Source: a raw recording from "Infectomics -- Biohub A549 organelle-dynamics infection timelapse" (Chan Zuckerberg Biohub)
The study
Live A549 human lung adenocarcinoma cells carrying fluorescent reporters were imaged in 3D over time on Mantis, a combined label-free and light-sheet fluorescence microscope. With this marker, 81 fields each were filmed of uninfected cells (well B2), dengue virus at MOI 5 (B3) and Zika virus at MOI 5 (B4).

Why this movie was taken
It is one field of the uninfected control, to which no virus or vehicle was added; it was not chosen for what it shows and may be uneventful. Left: fluorescence, green = CAAX-mScarlet (plasma membrane), magenta = H2B-IFP (nucleus). Right: label-free phase of the same field, one plane. No channel reports infection. 11 frames, 120 min apart, from 5 h to 25 h after the other wells were infected (taking the archive's hours post perturbation as the first frame); 0.260 µm per pixel. Fluorescence is a projection that may not span the cells' whole depth, reduced in size, with fixed contrast and gamma 0.7; the brightest parts can saturate. Bleaching, drift and focus are uncorrected. Fields of one well can overlap, so they are not independent replicates.

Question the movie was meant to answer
How do the membrane, nuclei and label-free appearance of uninfected A549 cells behave over these 20 h, as a comparison for the infected wells?

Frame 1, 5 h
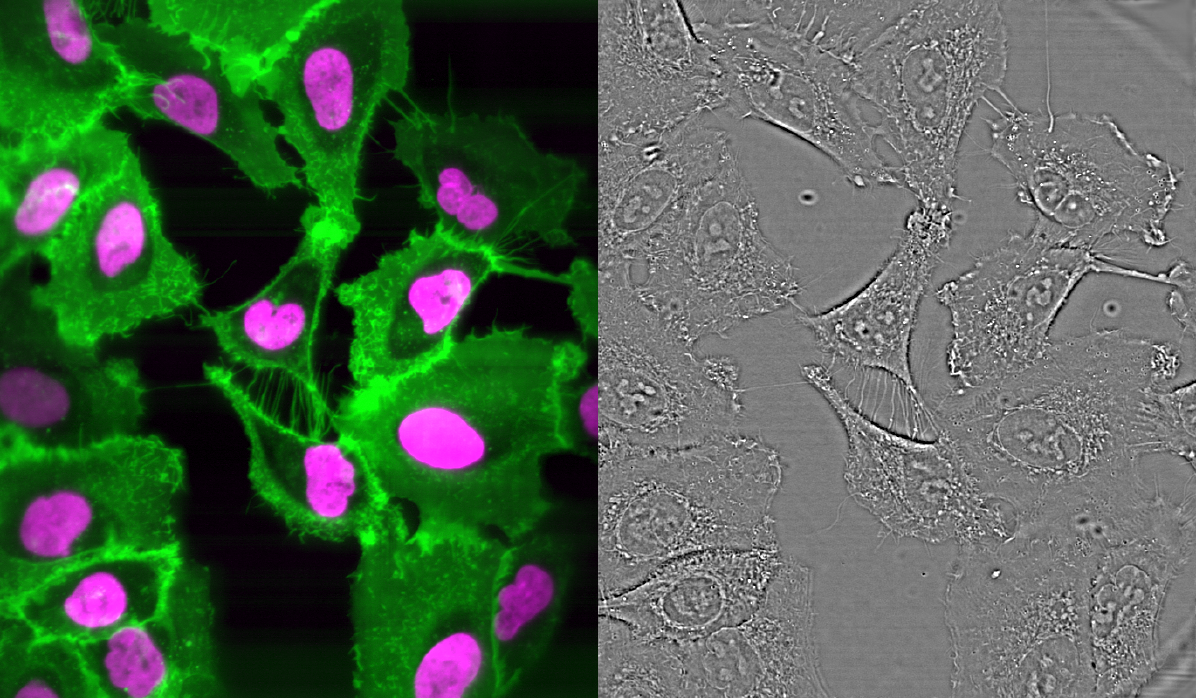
These are A549 cells, an epithelial line from a lung adenocarcinoma, which normally crawl, make and break contacts, and divide roughly once a day in culture. The CAAX tail of mScarlet is lipid-modified and anchors it to the inner face of the plasma membrane, so signal rises where membrane folds, ruffles or overlaps a neighbour. H2B-IFP is built into chromatin and reports nuclear shape and mitosis. With no virus added, this field shows how much movement, division and death occur without infection, the baseline for judging the dengue and Zika wells.

The cells are now well spread, attached and subconfluent, with open substrate to move into. Every clearly visible nucleus looks interphase, with no condensed mitotic chromosomes; phase resolves nucleoli and granules, probably vesicles and other organelles, clustered around nuclei. Some nuclei are notched or lobed, so irregular nuclei exist here without infection. Short membrane projections cover many cells. Two central cells face each other across a gap with concave, probably contractile edges, joined by parallel membrane strands. These are probably retraction fibres left as the cells pulled apart, although bridging filopodia, or sister cells separating after division, would look similar in one frame.

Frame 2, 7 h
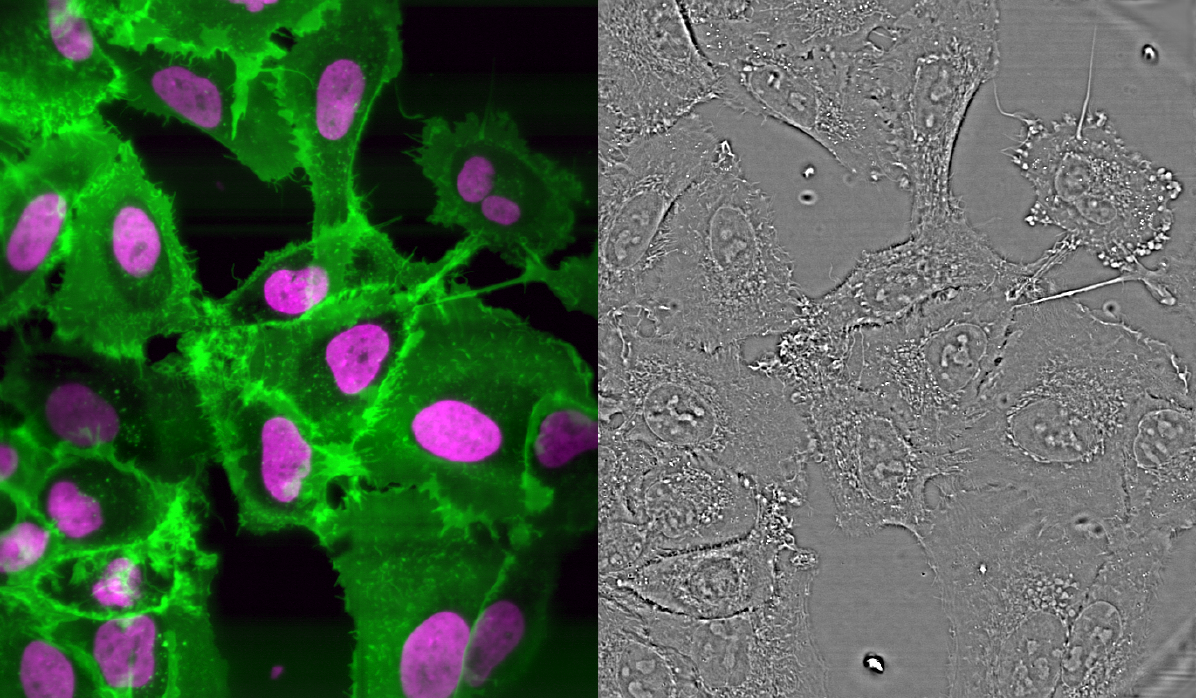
The right-hand neighbour has crawled into the gap between the two central cells, its nucleus advancing roughly 25 µm in two hours. It leaves taut membrane tails behind it, pointing back along its path, as expected if actin-driven protrusion at the front is outpacing adhesion release at the rear. Its body now fills the space that the parallel strands spanned, so that gap was transient, though what made the strands stays unresolved. Its nucleus, lobed before, is now smoother, so some irregularity here is probably reversible deformation by cell tension.

At the lower left, one large nucleus of about 280 µm² has probably become two of roughly 170 and 140 µm², lying side by side with near-equal H2B, the left one drawn to a tip toward the right. This fits a division completed within the interval, although immigration of one cell is not excluded. Other nuclei there entered from the edge.

The upper-right cell has lost its broad contact with the mover and pulled in its margins. Its paired nuclear lobes now look like two nuclei in one body, so it is probably binucleate. A refractile fragment about 3 µm across, positive for H2B, lies on the open substrate; it may be debris from a cell that died elsewhere. No mitotic figure is visible.

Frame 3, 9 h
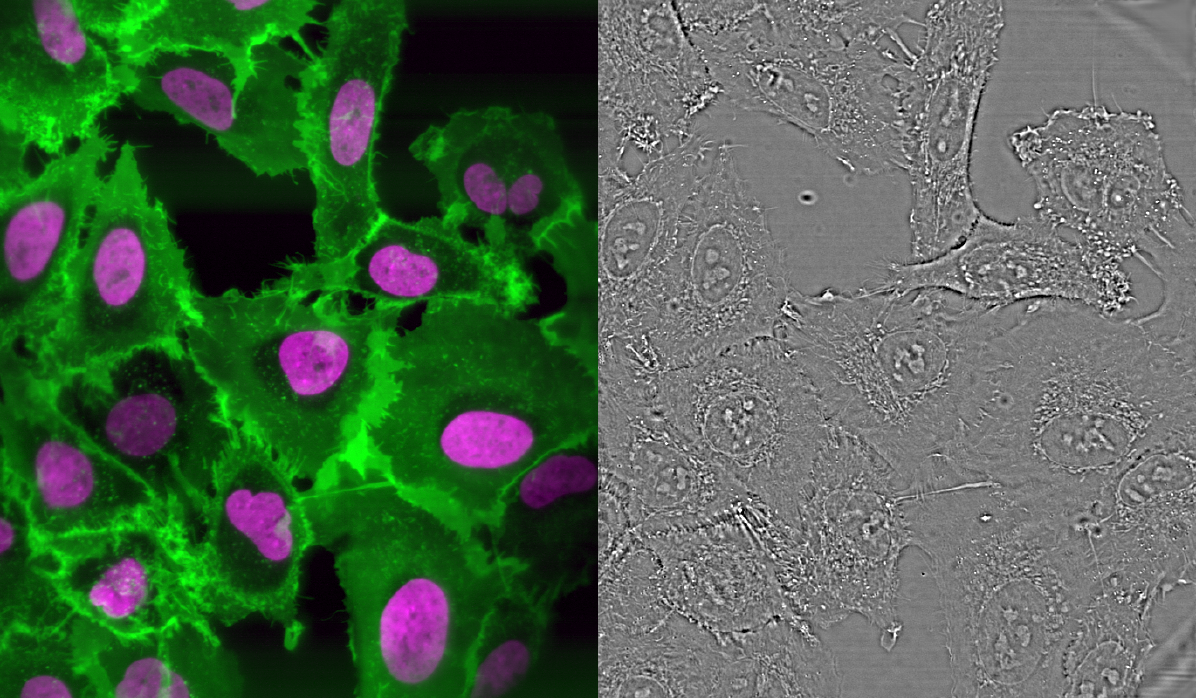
The two central cells have slid past each other in opposite directions, each probably following its own front-rear polarity. The upper one has its nucleus nearly 30 µm further right and is now a spindle, with a CAAX-rich, ruffled leading end and a narrow tail behind. The earlier mover keeps going left and has flattened into a broad sheet. Its strong CAAX seam with the right-hand cell is wider, as expected if the two lamellae overlap; the taut tails from 7 h are gone, probably released or covered by the spindle cell.

The lobed-nucleus cell below has moved down into open substrate, leaving a thin strand to its neighbour, probably a retraction fibre. Its nucleus is more deeply indented, so deformation can also increase without infection; the pale patch on it is probably membrane overlying it in projection.

The two lower-left nuclei that probably arose by division are moving apart, the left one now mostly out of view.

The upper-right cell has partly respread, its CAAX margin less spiky although phase still shows a knobbly rim, and it holds two nuclei, which supports binucleation. No mitosis or death is visible.

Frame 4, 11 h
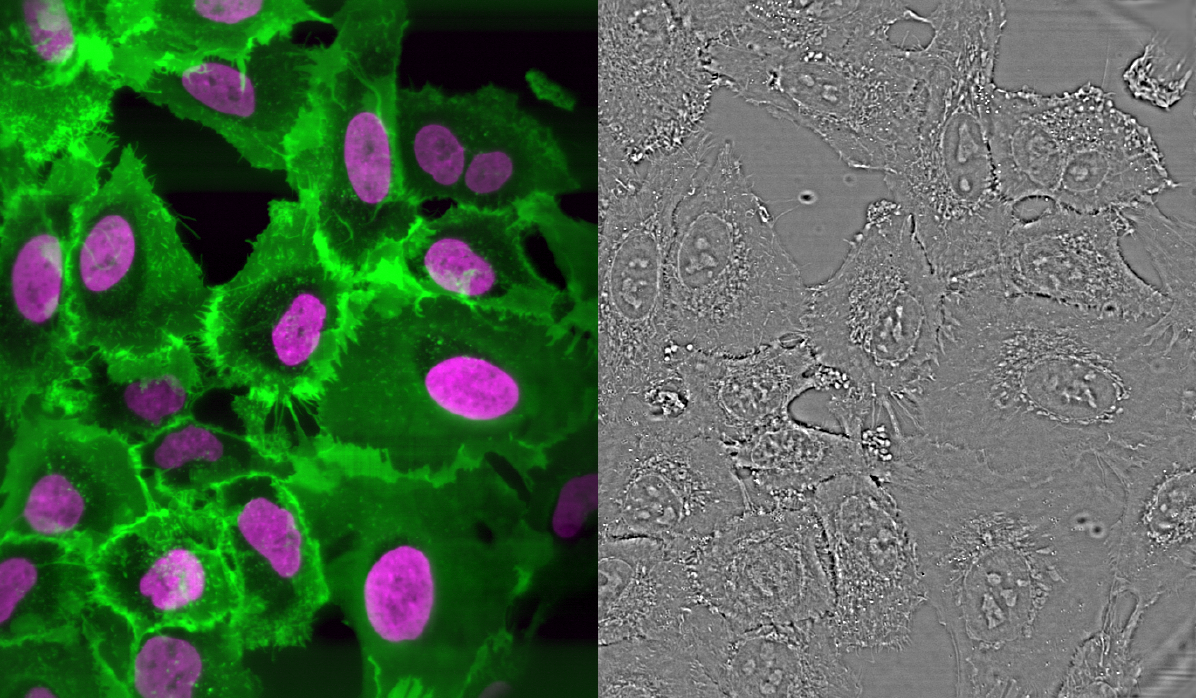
One cell left of centre has probably divided between frames. A single dim H2B nucleus of about 230 µm² sat there at 9 h; now there are two similarly dim nuclei of about 140 µm² each, separated by a CAAX-rich border and an open gap. A549 mitosis commonly takes about an hour, so it could fall unseen within this interval. The pair would then be daughters already back in interphase and respreading. Immigration of another dim cell is less likely.

At the lower left, the remaining nucleus of the pair that probably arose by division by 7 h now has a fine H2B-positive thread drawn from its edge, pointing down toward the side where its likely sister left view. This is probably a chromatin bridge, DNA still shared by two daughters in interphase; such bridges can persist for many hours after division (PMC7347108).

The central mover has turned: it has withdrawn from its lower neighbours, leaving radiating strands, probably retraction fibres, and extends a protrusion upward into the gap. Its body is narrower and its nucleus more elongated, consistent with nuclear shape following cell tension. The lobed nucleus below is less indented, so its deep notch was partly reversible. The upper-right cell keeps two nuclei without a membrane seam between them, strengthening the case for binucleation.

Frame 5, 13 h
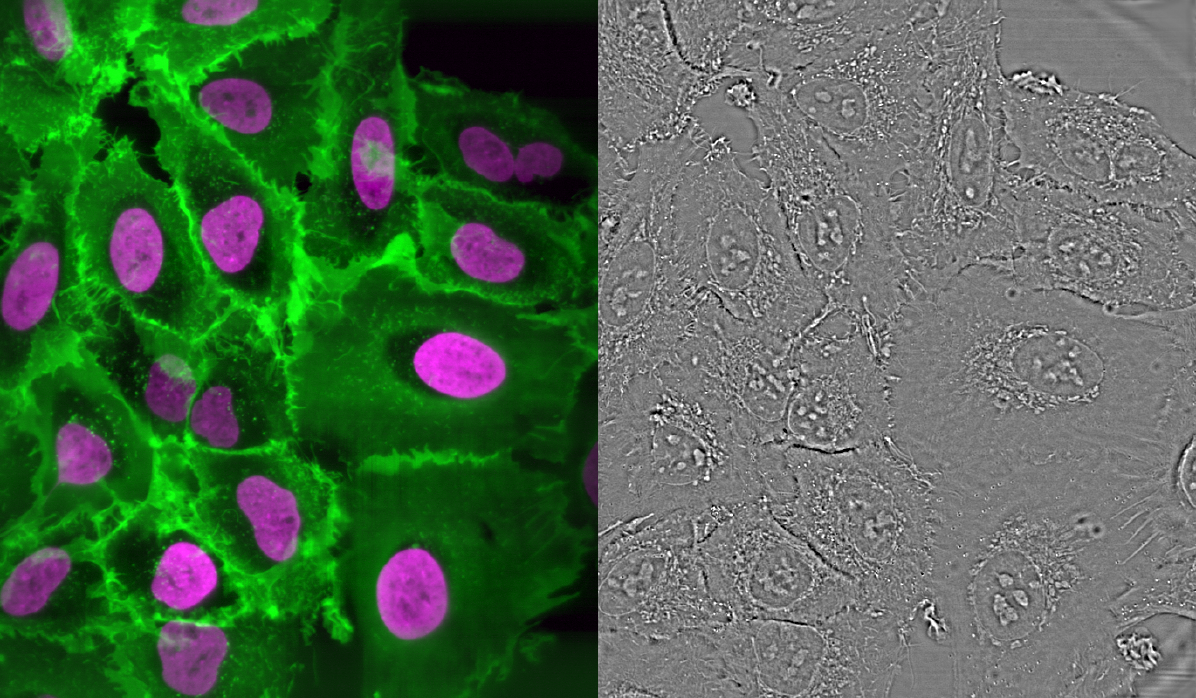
The central mover has followed the protrusion it sent out at 11 h and closed most of the gap. Its nucleus has travelled roughly 30 µm up and left, and its body now meets the left-hand cell along a narrow CAAX-rich seam where the two edges abut. Its nucleus has become broader and less elongated as the body spread, again consistent with cell tension shaping it. The radiating strands behind it are gone, and the space it left has been taken over by neighbours.

The two dim cells, probably sisters, have spread into part of that space. Their nuclei now lie side by side across a thin curved membrane border, about 14 µm apart, and the gap between them has closed. Their matching dimness and closeness fit a recent division, but do not prove it.

The cell with the H2B thread has moved up and right, and the thread has lengthened behind it while the nucleus is pulled to a point at its base. A chromatin bridge under tension between separating cells would look like this.

The binucleate cell has shifted right with both nuclei together. One lower-left nucleus is rounder and brighter, but phase still shows nucleoli, so it is not clearly mitotic. No death is visible.

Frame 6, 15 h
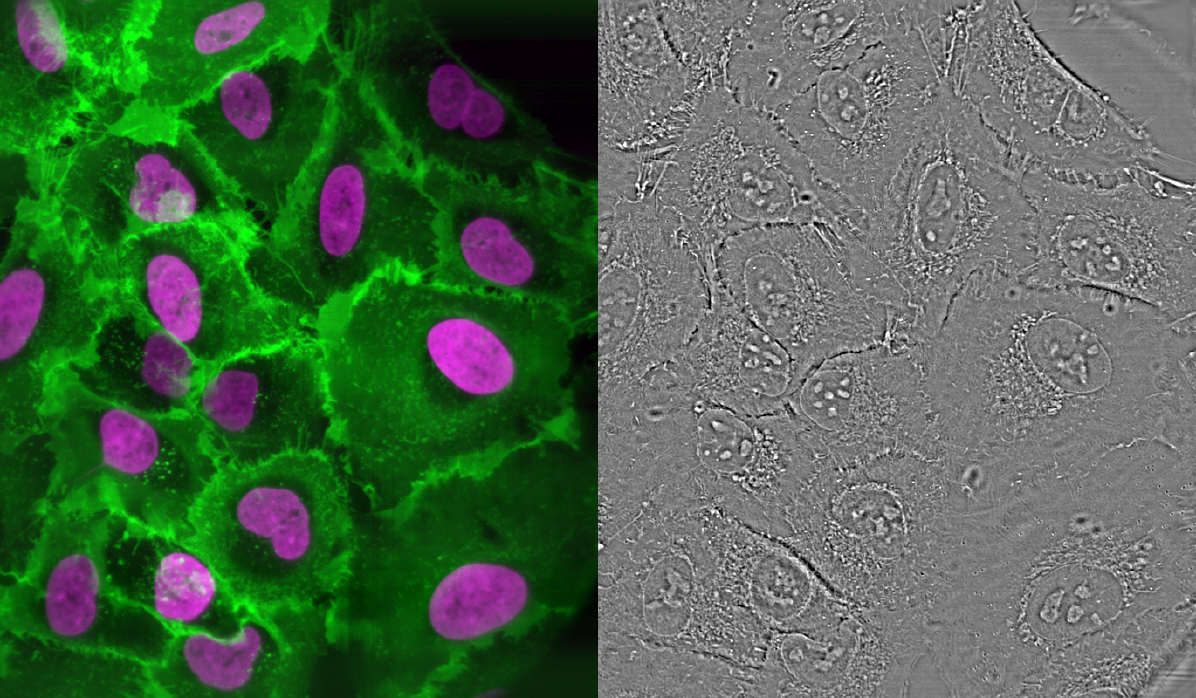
The two cells that met along a seam at 13 h have rearranged from side by side to one above the other. Judging by nuclear shape and nucleolar pattern, the central mover probably continued up and left while its oval-nucleus neighbour slid down and right into the vacated space, though the two-hour gap leaves the opposite pairing possible. The upper nucleus is now lobed, so crowding or tension can reshape nuclei repeatedly here. The small gap above them has filled, with strong CAAX signal where cell margins probably overlap.

The probable sisters keep matching dim H2B but have drifted slightly apart, and the left one is partly overlapped by the oval-nucleus cell. The cell with the H2B thread has moved about 12 µm further right, and the thread, probably a chromatin bridge, still trails toward the left edge. The binucleate cell has moved upward with both nuclei pressed together, and cells in that corner have advanced over open substrate.

The bright lower-left nucleus still has nucleoli, arguing against mitosis at either time point. The nucleus below it has become bean-shaped, its notch lined by membrane signal. No mitosis or death is visible.

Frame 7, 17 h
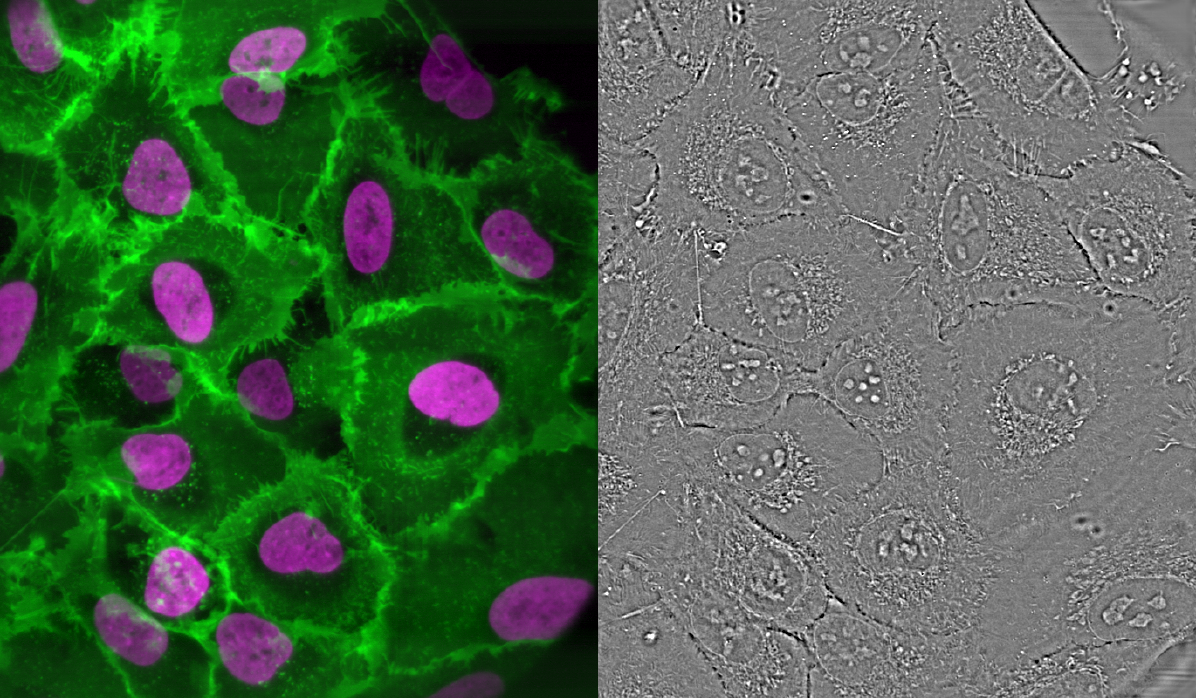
The two dim-nucleus cells, probably sisters, are separating: the right one has moved right and their nuclei are now about 30 µm apart instead of 19, consistent with independent crawling after a division. The cell below them has spread a broad, smooth lamella beneath and between them, probably filling space they vacated. As it moves right, its H2B thread has become long, curved and thin: about 40 µm of it can be followed to the left edge of the view. Crawling is probably stretching a chromatin bridge whose other end lies in a cell out of sight.

The large right-hand cell has drawn back the broad ruffle at its left margin and its nucleus has turned. Gaps now separate several of these cells, so the sheet is still opening and closing.

The upper-left lobed nucleus is smooth again, the bean-shaped one below has rounded, and the notched lower nucleus has turned and become less indented, adding to the evidence for reversible deformation. Two upper nuclei now touch; they were apart at 15 h, so this is probably cells overlapping, not division.

The binucleate cell still has both nuclei. Granular material beyond its margin carries no H2B and may be shed membrane or debris. No mitotic or fragmented chromatin is visible.

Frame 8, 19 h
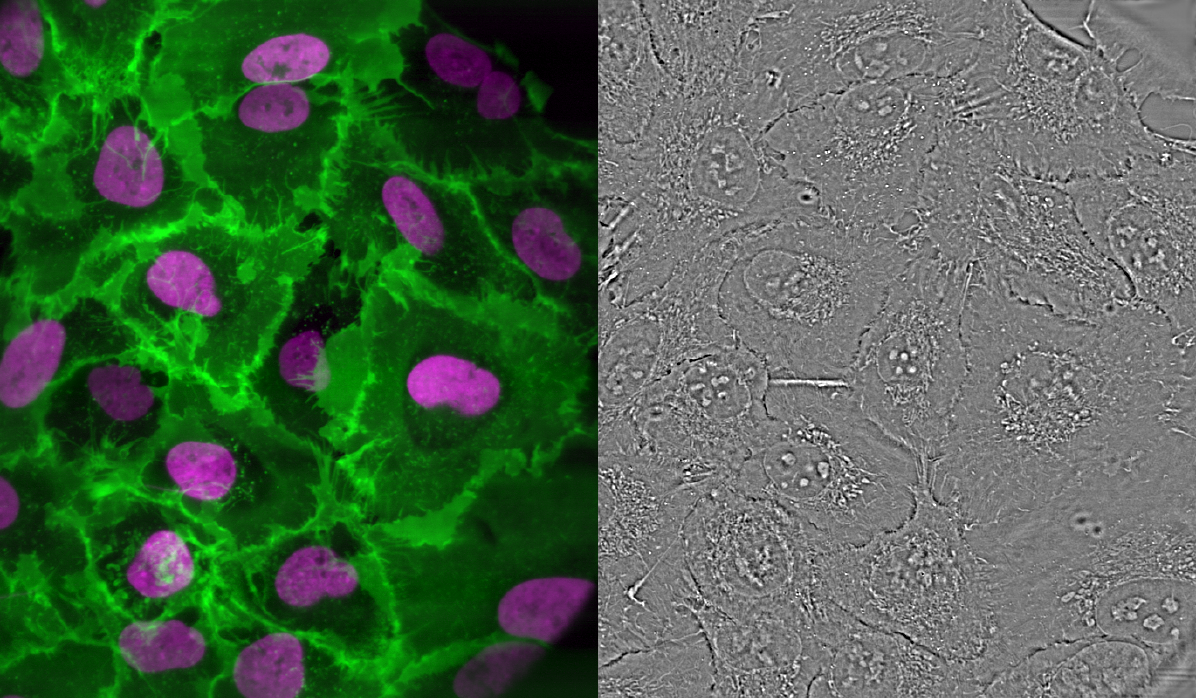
The chromatin bridge at the lower left has probably broken. A short H2B-positive stub of about 10 µm remains on the cell below the sisters, and a separate one points in from the left edge, with some 35 µm between their ends where the thread ran at 17 h. In other human cells, actomyosin pulling as motile daughters separate breaks such bridges in interphase (PMC7347108); force itself is not reported here.

The probable sisters keep parting: their dim nuclei are now about 1.6 times as far apart as at 17 h. Phase shows a straight, bright strand spanning the space between them, perhaps a stretched contact or retraction fibre, though a membrane fold would look similar. The large right-hand cell has reversed its earlier withdrawal, sending a smooth lamella with a fingered edge across the right sister's nucleus. This is probably overlap of neighbours; projection cannot say which lies on top.

The oval nucleus of the upper central cell now carries a small terminal lobe and branching CAAX lines, probably membrane folds or neighbouring protrusions. The large cell's nucleus has also gained an indentation, so nuclei continue to deform without infection.

The two upper nuclei that touched are now divided by a thin membrane line, supporting two abutting cells. The binucleate cell's nuclei are more clearly distinct but still share one cell body. No mitosis or death is visible.

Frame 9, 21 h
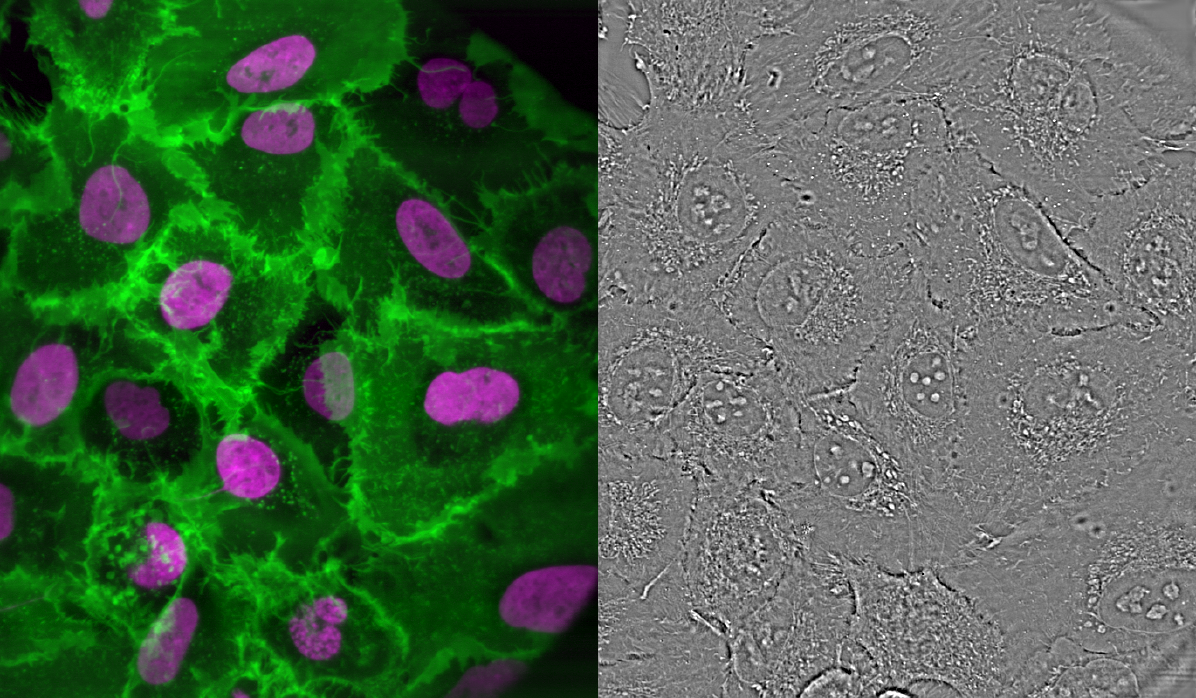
The cell with the notched lower nucleus has entered mitosis, the first mitotic figure in this field. Its H2B has condensed into coarse granules throughout a nucleus that has shrunk from about 260 to 200 µm², while phase no longer resolves nucleoli: probably prophase. The nucleus keeps a small, nearly pinched-off lobe. Just below, two refractile domes now stand side by side at the lower edge where an interphase nucleus lay at 19 h, probably a cell in late division, though the edge hides its chromatin.

In one lower-left cell, CAAX-bright blobs and rings have multiplied beside the nucleus, which is now indented into a crescent. Swollen endosomes or macropinosomes pressing on it would explain this, though overlying membrane folds could contribute. So such internal membrane probably occurs without virus.

The probable sisters have almost stopped separating, and the strand between them is shorter and oblique, fitting a temporary contact or fold. The right-hand cell's lamella covers more of the right sister's nucleus. The upper central nucleus has lost its terminal lobe. The cell below the sisters has moved right and narrowed, still carrying its H2B stub; the opposing stub at the left edge reaches further in, supporting two ends of one broken bridge.

